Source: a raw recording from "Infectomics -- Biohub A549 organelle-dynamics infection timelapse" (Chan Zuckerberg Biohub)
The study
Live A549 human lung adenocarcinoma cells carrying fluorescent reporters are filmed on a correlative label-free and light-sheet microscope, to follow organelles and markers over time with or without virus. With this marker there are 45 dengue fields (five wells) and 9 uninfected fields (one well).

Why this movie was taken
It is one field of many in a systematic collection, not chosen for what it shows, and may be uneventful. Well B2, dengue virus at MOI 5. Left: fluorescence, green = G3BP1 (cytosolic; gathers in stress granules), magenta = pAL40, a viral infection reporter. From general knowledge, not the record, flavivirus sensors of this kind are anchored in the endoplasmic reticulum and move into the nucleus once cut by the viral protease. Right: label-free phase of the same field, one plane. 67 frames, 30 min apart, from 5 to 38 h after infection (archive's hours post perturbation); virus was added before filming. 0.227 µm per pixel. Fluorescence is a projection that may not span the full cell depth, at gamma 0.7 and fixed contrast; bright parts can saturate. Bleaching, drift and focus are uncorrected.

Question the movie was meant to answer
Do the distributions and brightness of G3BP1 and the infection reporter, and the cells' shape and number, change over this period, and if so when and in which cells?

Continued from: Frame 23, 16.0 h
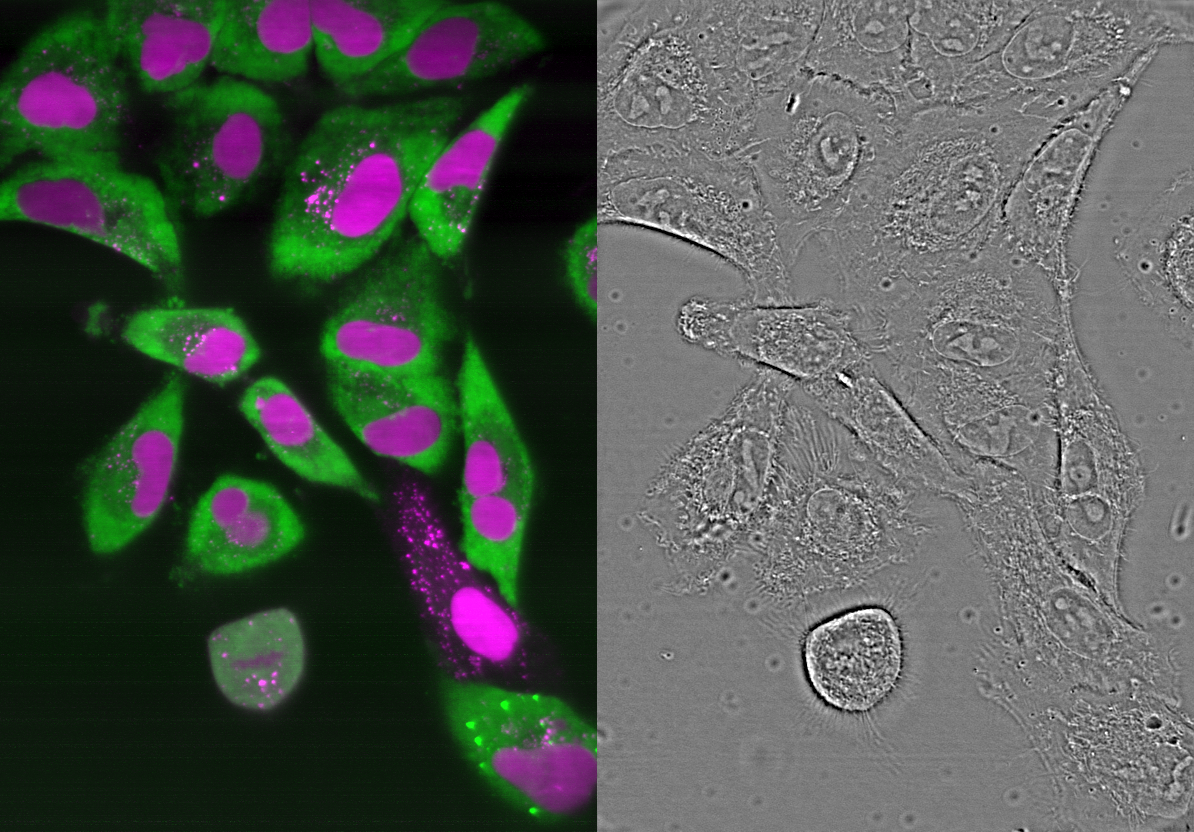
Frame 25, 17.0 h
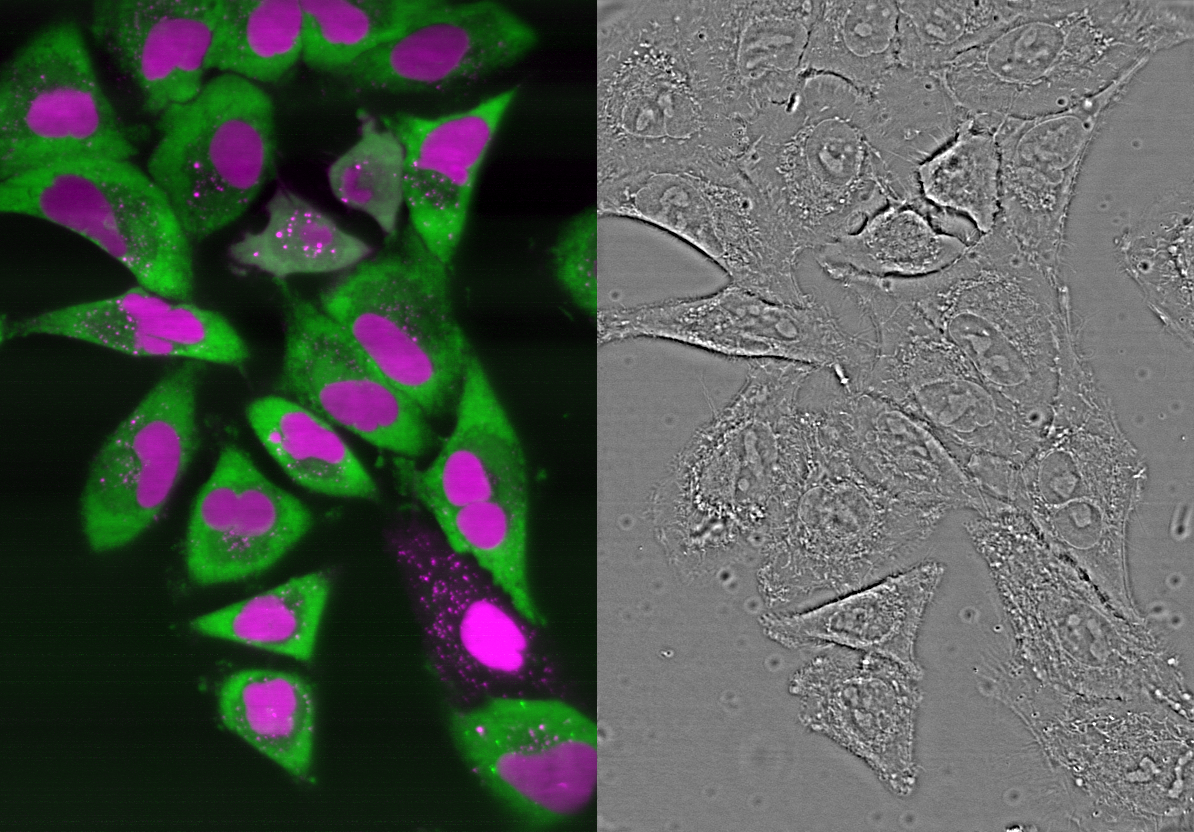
Cell division continues in cells with strong nuclear pAL40, so the presumed infection has not blocked the cycle by 17 h. The isolated lower cell completes division by 16.5 h, and by 17.0 h its daughters have spread, with pAL40 back in both nuclei. The puncta-rich cell goes from flat at 16.0 h to rounded at 16.5 h, its soluble reporter mixed with G3BP1, then to two contracted daughters at 17.0 h. Their small nuclei are only starting to re-collect pAL40, and one inherits more puncta.

The large central cell's daughters have irregular nuclei: one is deeply cleft, the other has a small pAL40-filled bud or micronucleus. This may be incomplete post-mitotic reshaping or missegregation, and need not be viral.

The long lower cell's G3BP1 foci are now dissolving: about fifteen at 16.0 h fall to eleven at 16.5 h and seven smaller ones at 17.0 h, while its diffuse G3BP1 holds steady or rises slightly. A gradual loss after some four hours is what stress granules do as translation resumes, although translation is not measured. G3BP1 elsewhere remains smooth.

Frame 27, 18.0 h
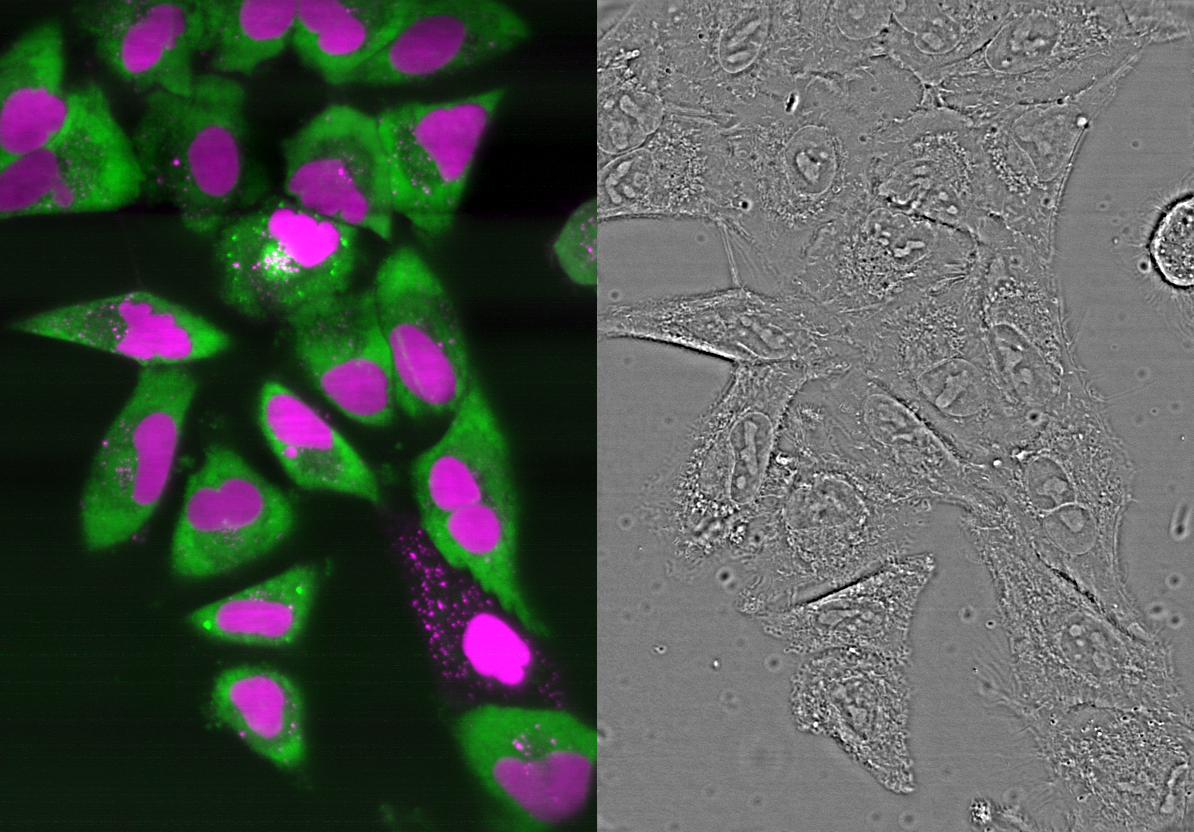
One daughter of the puncta-rich cell now makes a strong, abrupt stress-granule-like response. Both daughters respread by 17.5 h with smooth G3BP1 and pAL40-refilled nuclei. By 18.0 h the one with more puncta has many discrete G3BP1 foci throughout its cytoplasm, while its diffuse G3BP1 begins to dim, as expected if dissolved protein condenses with stalled mRNA. Flattening could add to the dimming. The largest G3BP1 mass, beside the nucleus, overlaps the pAL40 puncta, so an aggregate or lysosomal collection remains possible there. Its nucleus is lobed and intensely pAL40-positive, so stress from viral replication is plausible, but its sister stays smooth, and equally strong nuclei elsewhere lack foci.

The long lower cell finishes the opposite process, its last foci all but gone by 18.0 h, so the two cells are out of step. One daughter of the isolated lower cell gains a few G3BP1 spots near its tips, more ambiguous given their marginal position. The large central cell's daughters keep their cleft and nuclear bud, which makes brief post-mitotic reshaping less likely. The cell at the right edge rounds up, perhaps for mitosis.

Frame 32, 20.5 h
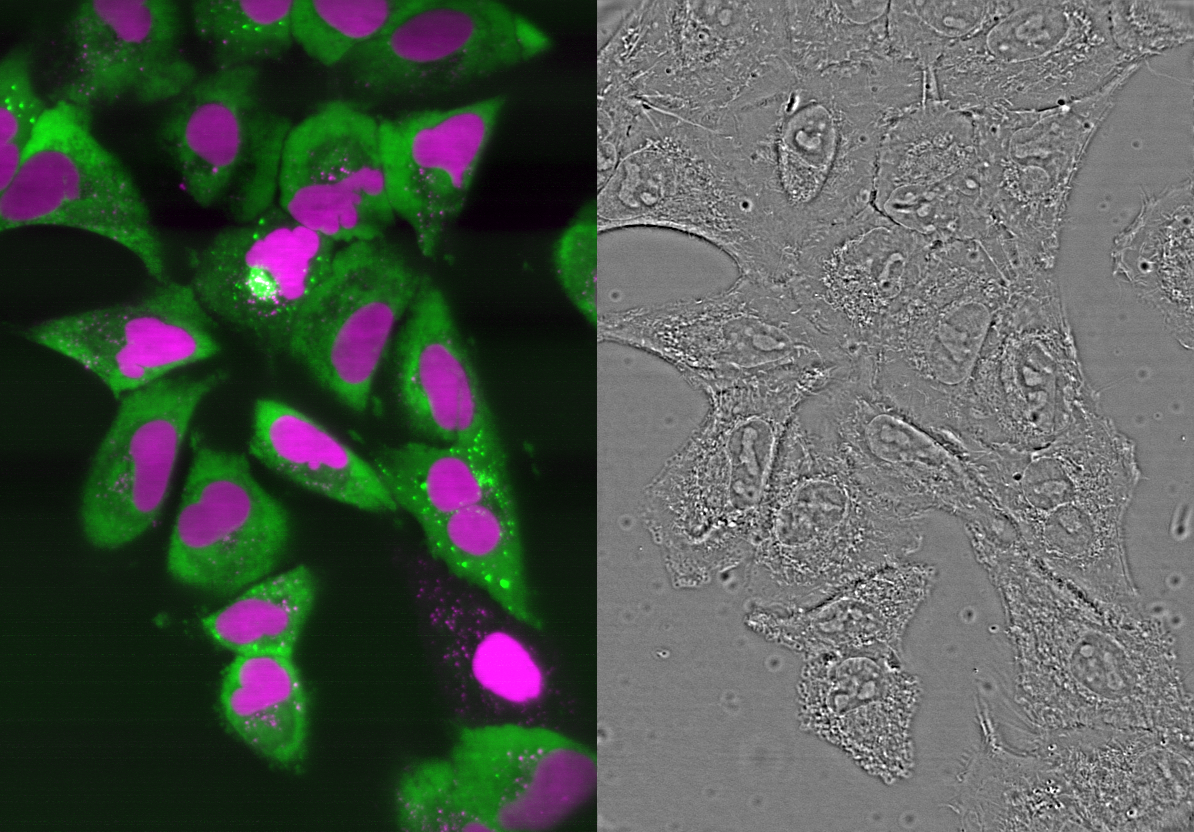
G3BP1 condensation appears in more cells, strengthening the case for stress granules. In the cell with two abutting nuclei, which is the formerly migrating binucleate cell, smooth G3BP1 gives way to foci at 18.5 h; by 19.0 h they occupy much of the cytoplasm and persist to 20.5 h. Its diffuse G3BP1 does not fall more than the rest of the field's, so only a small part of the protein has condensed. No mitosis precedes this, so recent division is not required. A left-edge cell also keeps foci from 18.5 h, and an upper cell gains some by 20.0 h.

In the puncta-rich cell's daughter, fine foci become larger and rounder by 18.5–19.0 h, as fusing condensates would, then many shrink or disperse, while its diffuse pool stays clearly dimmer. A compact G3BP1 and pAL40 cluster remains in its nuclear indentation. Viral RNA sensing and translational arrest could drive the granules, but many pAL40-positive cells stay smooth, so nuclear reporter alone does not predict them.

The right-edge cell was leaving mitosis: rounded with no distinct nucleus at 18.0 h, it has a small re-forming nucleus at 18.5 h as it blebs and a pAL40-filled one at 19.0 h, any sister lying out of view. The nuclear bud is no longer distinct, so reshaping or overlap is possible.

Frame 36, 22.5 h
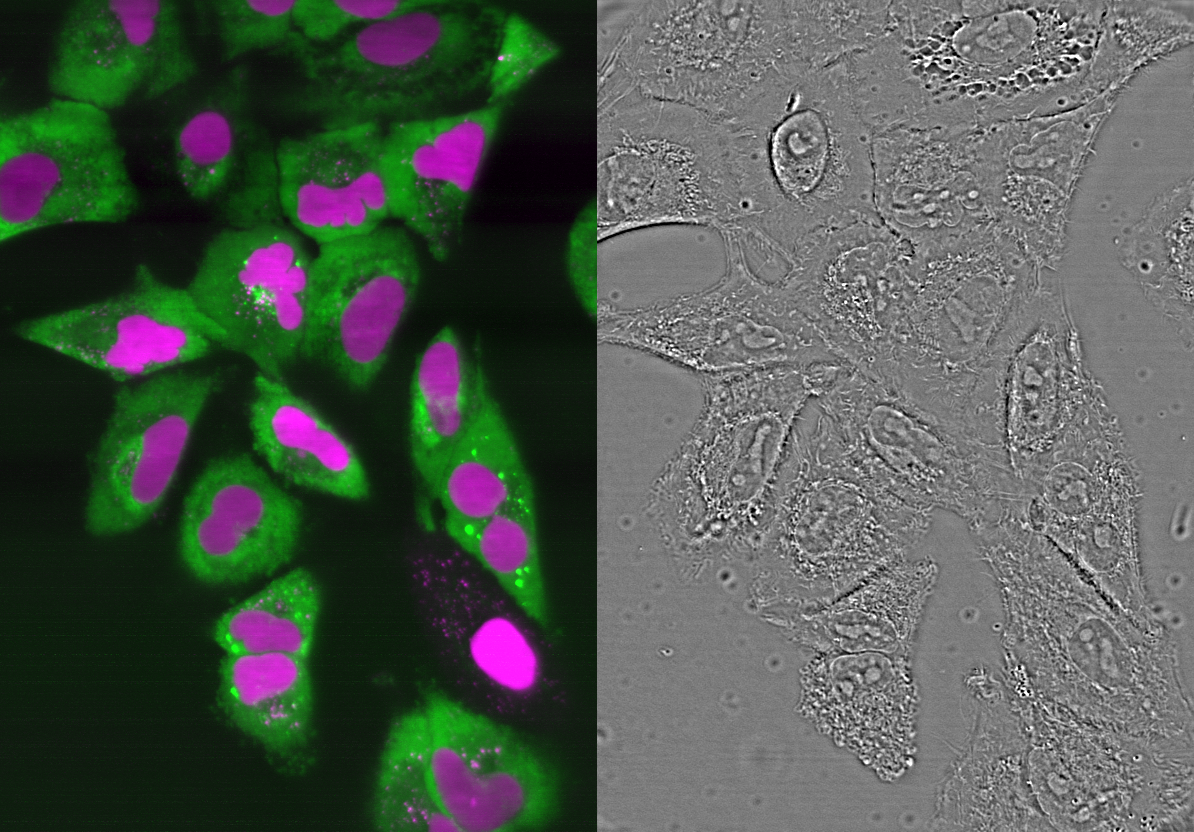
G3BP1 condensates are now coarsening and partly dissolving. In the cell with two nuclei, the many fine foci of 20.5 h become fewer, larger and rounder by 22.5 h. Fusion or ripening explains the larger bodies; its diffuse pool changes no more than the field's, so how much protein is released is unclear. The isolated lower pair moves the other way, with rounded foci appearing beside their shared border from 21.0 h and growing. Their position away from the tips makes stress granules more plausible than I allowed at 18 h.

The puncta-rich cell's daughter loses much of its bright G3BP1 cluster by 21.0 h and its diffuse cytoplasmic G3BP1 rises by more than a third, so that cluster was at least partly reversible rather than a fixed aggregate. Its nucleus grows more deeply lobed.

A pAL40-positive cell at the top becomes heavily vacuolated around its nucleus by 22.0 h, and by 22.5 h G3BP1 is patchy there. Swollen ER or endosomes could cause this; packed vacuoles like these are absent from the two uninfected fields compared, which suggests a link to dengue without proving it. No cell visibly divides or dies.

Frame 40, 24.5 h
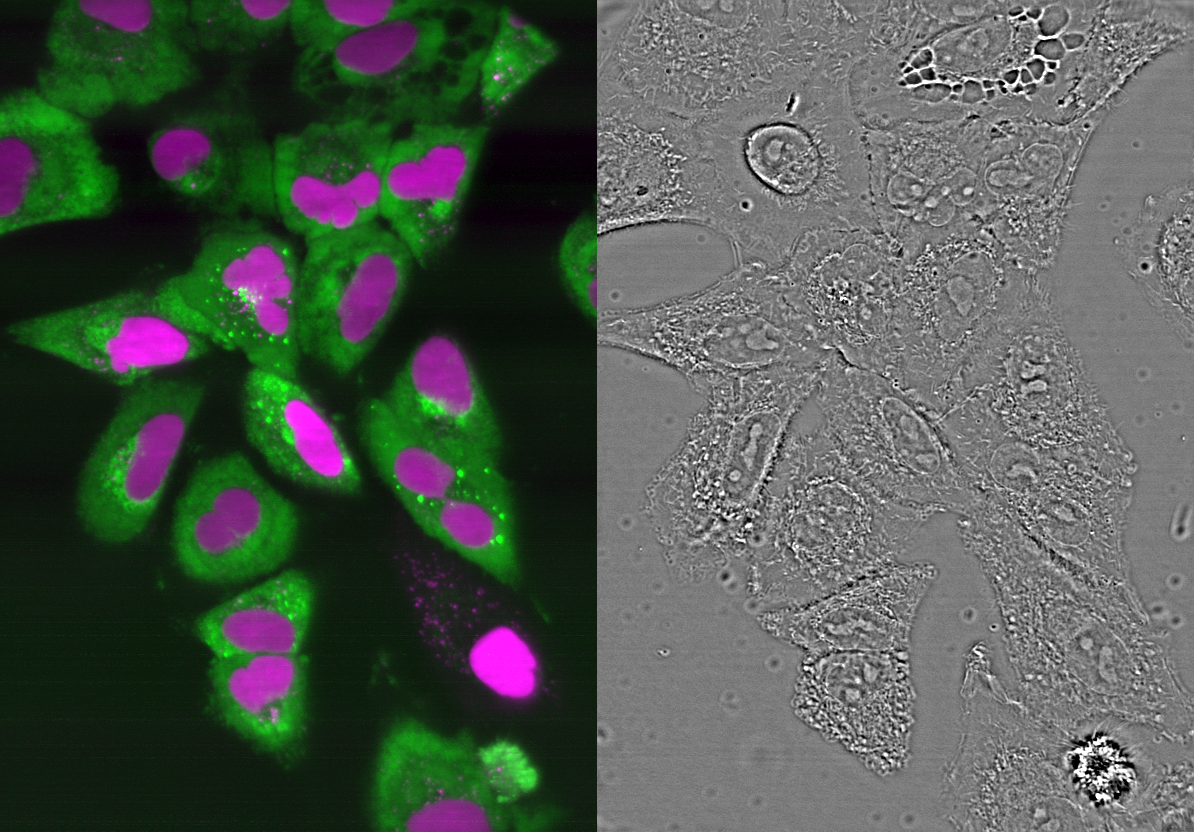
G3BP1 condensation is proving cyclic and unsynchronised. The spindle-shaped cell with an intense pAL40 nucleus gains foci from 23.5 h that are large and numerous by 24.5 h, while the puncta-rich cell's daughter, which had largely cleared, scatters fresh foci through its cytoplasm. The isolated pair reverses its earlier growth: its lower cell loses its large foci by 23.5 h. Assembly, dissolution and renewed assembly suit stress granules better than fixed aggregates. In dengue-infected liver cells only a few, sporadically oscillating granules have been reported, eIF2α phosphorylation stays at its basal level, and host translation is repressed independently of PKR [PMC5225315]. So it is an open question which kinase, if any, drives the cycles in these lung cells.

The first clear death occurs at the lower edge. A cell still spread at 23.5 h is a shrunken, blebbing, highly refractile body by 24.0 h and compact by 24.5 h. Such abrupt collapse suggests apoptosis, but its cause is unproven.

The vacuolated cell's vacuoles become fewer and larger, probably by fusion and swelling, leaving G3BP1-free holes around an intact, pAL40-positive nucleus.

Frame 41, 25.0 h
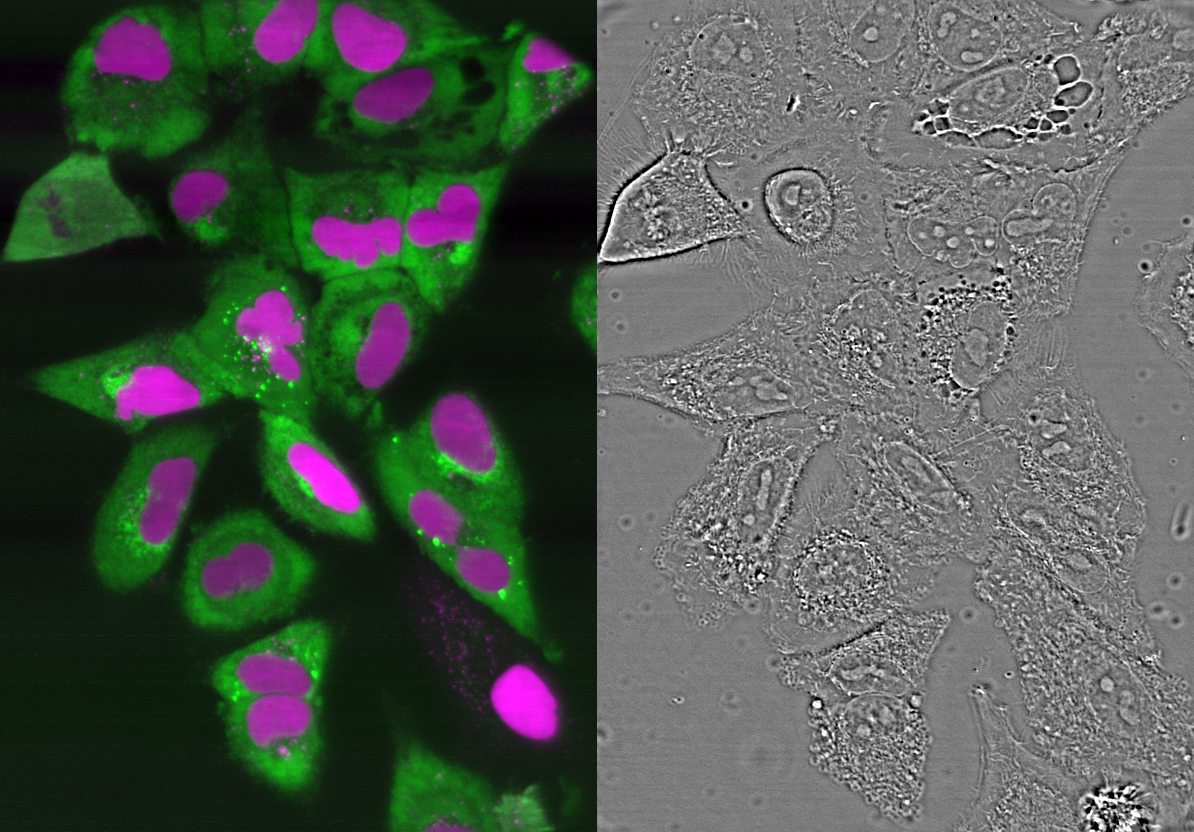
The spindle-shaped cell clears most of its G3BP1 condensates within 30 min. The large foci of 24.5 h are nearly gone and its G3BP1 is smooth again, while the puncta-rich cell's daughter keeps many discrete foci. Loss in one cell beside persistence in another argues against a focus change and fits a cell-autonomous stress cycle, probably with translation resuming, though translation is not measured here.

The left-edge cell enters mitosis. It was spread with a pAL40-filled nucleus at 24.5 h; now it is contracted and bounded by retraction fibres, with pAL40 and G3BP1 mixed around irregular chromosomes that exclude both. A cell with nuclear reporter can therefore still reach mitosis at 25 h, while others cycle through G3BP1 condensation.

Vacuolation appears to reach a second cell, the one with the smooth oval nucleus beside the puncta-rich daughter. Small vesicles now ring its nucleus in phase, matched by G3BP1-free holes. Swollen endosomes or ER are possible, and a viral cause remains unproven.

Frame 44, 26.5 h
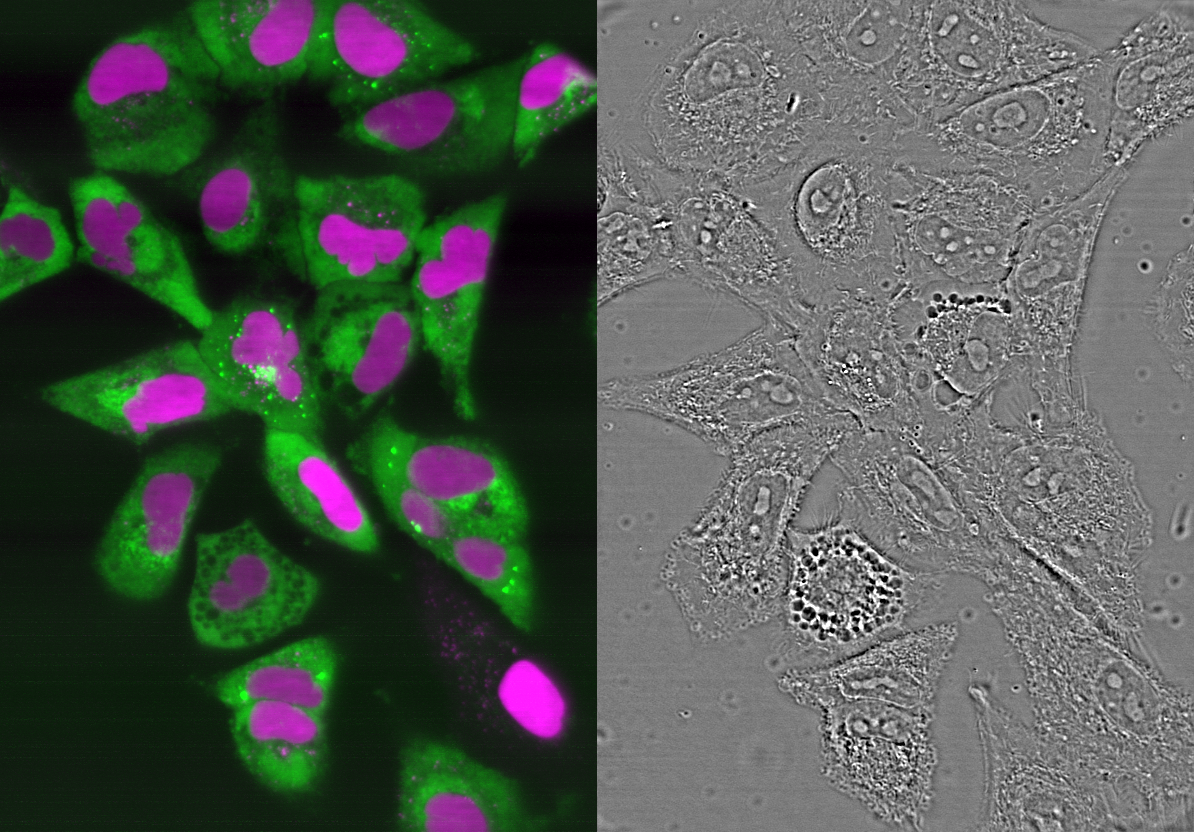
Vacuolation proves reversible and moves from cell to cell, so I should not treat it as steady swelling toward death. The first vacuolated cell, near the top, loses its large vacuoles stepwise and is almost clear by 26.5 h, with smooth G3BP1 and an intact pAL40-positive nucleus. Meanwhile the cell above the isolated pair turns a ring of fine vesicles into packed vacuoles that exclude G3BP1, and the second vacuolated cell keeps fewer, mostly along one border. Swollen endosomes that later shrink or fuse with the plasma membrane would explain this; swollen ER is possible, and dengue's role remains unproven.

The left-edge cell finishes dividing by 25.5 h, and its daughters re-collect pAL40 in their nuclei as they spread. One nucleus becomes lobed by 26.5 h, perhaps from imperfect segregation or reshaping.

A top-edge cell gains scattered G3BP1 foci from 26.0 h, while the spindle-shaped cell stays smooth and the puncta-rich cell's daughter keeps its foci: stress-granule-like responses remain unsynchronised.

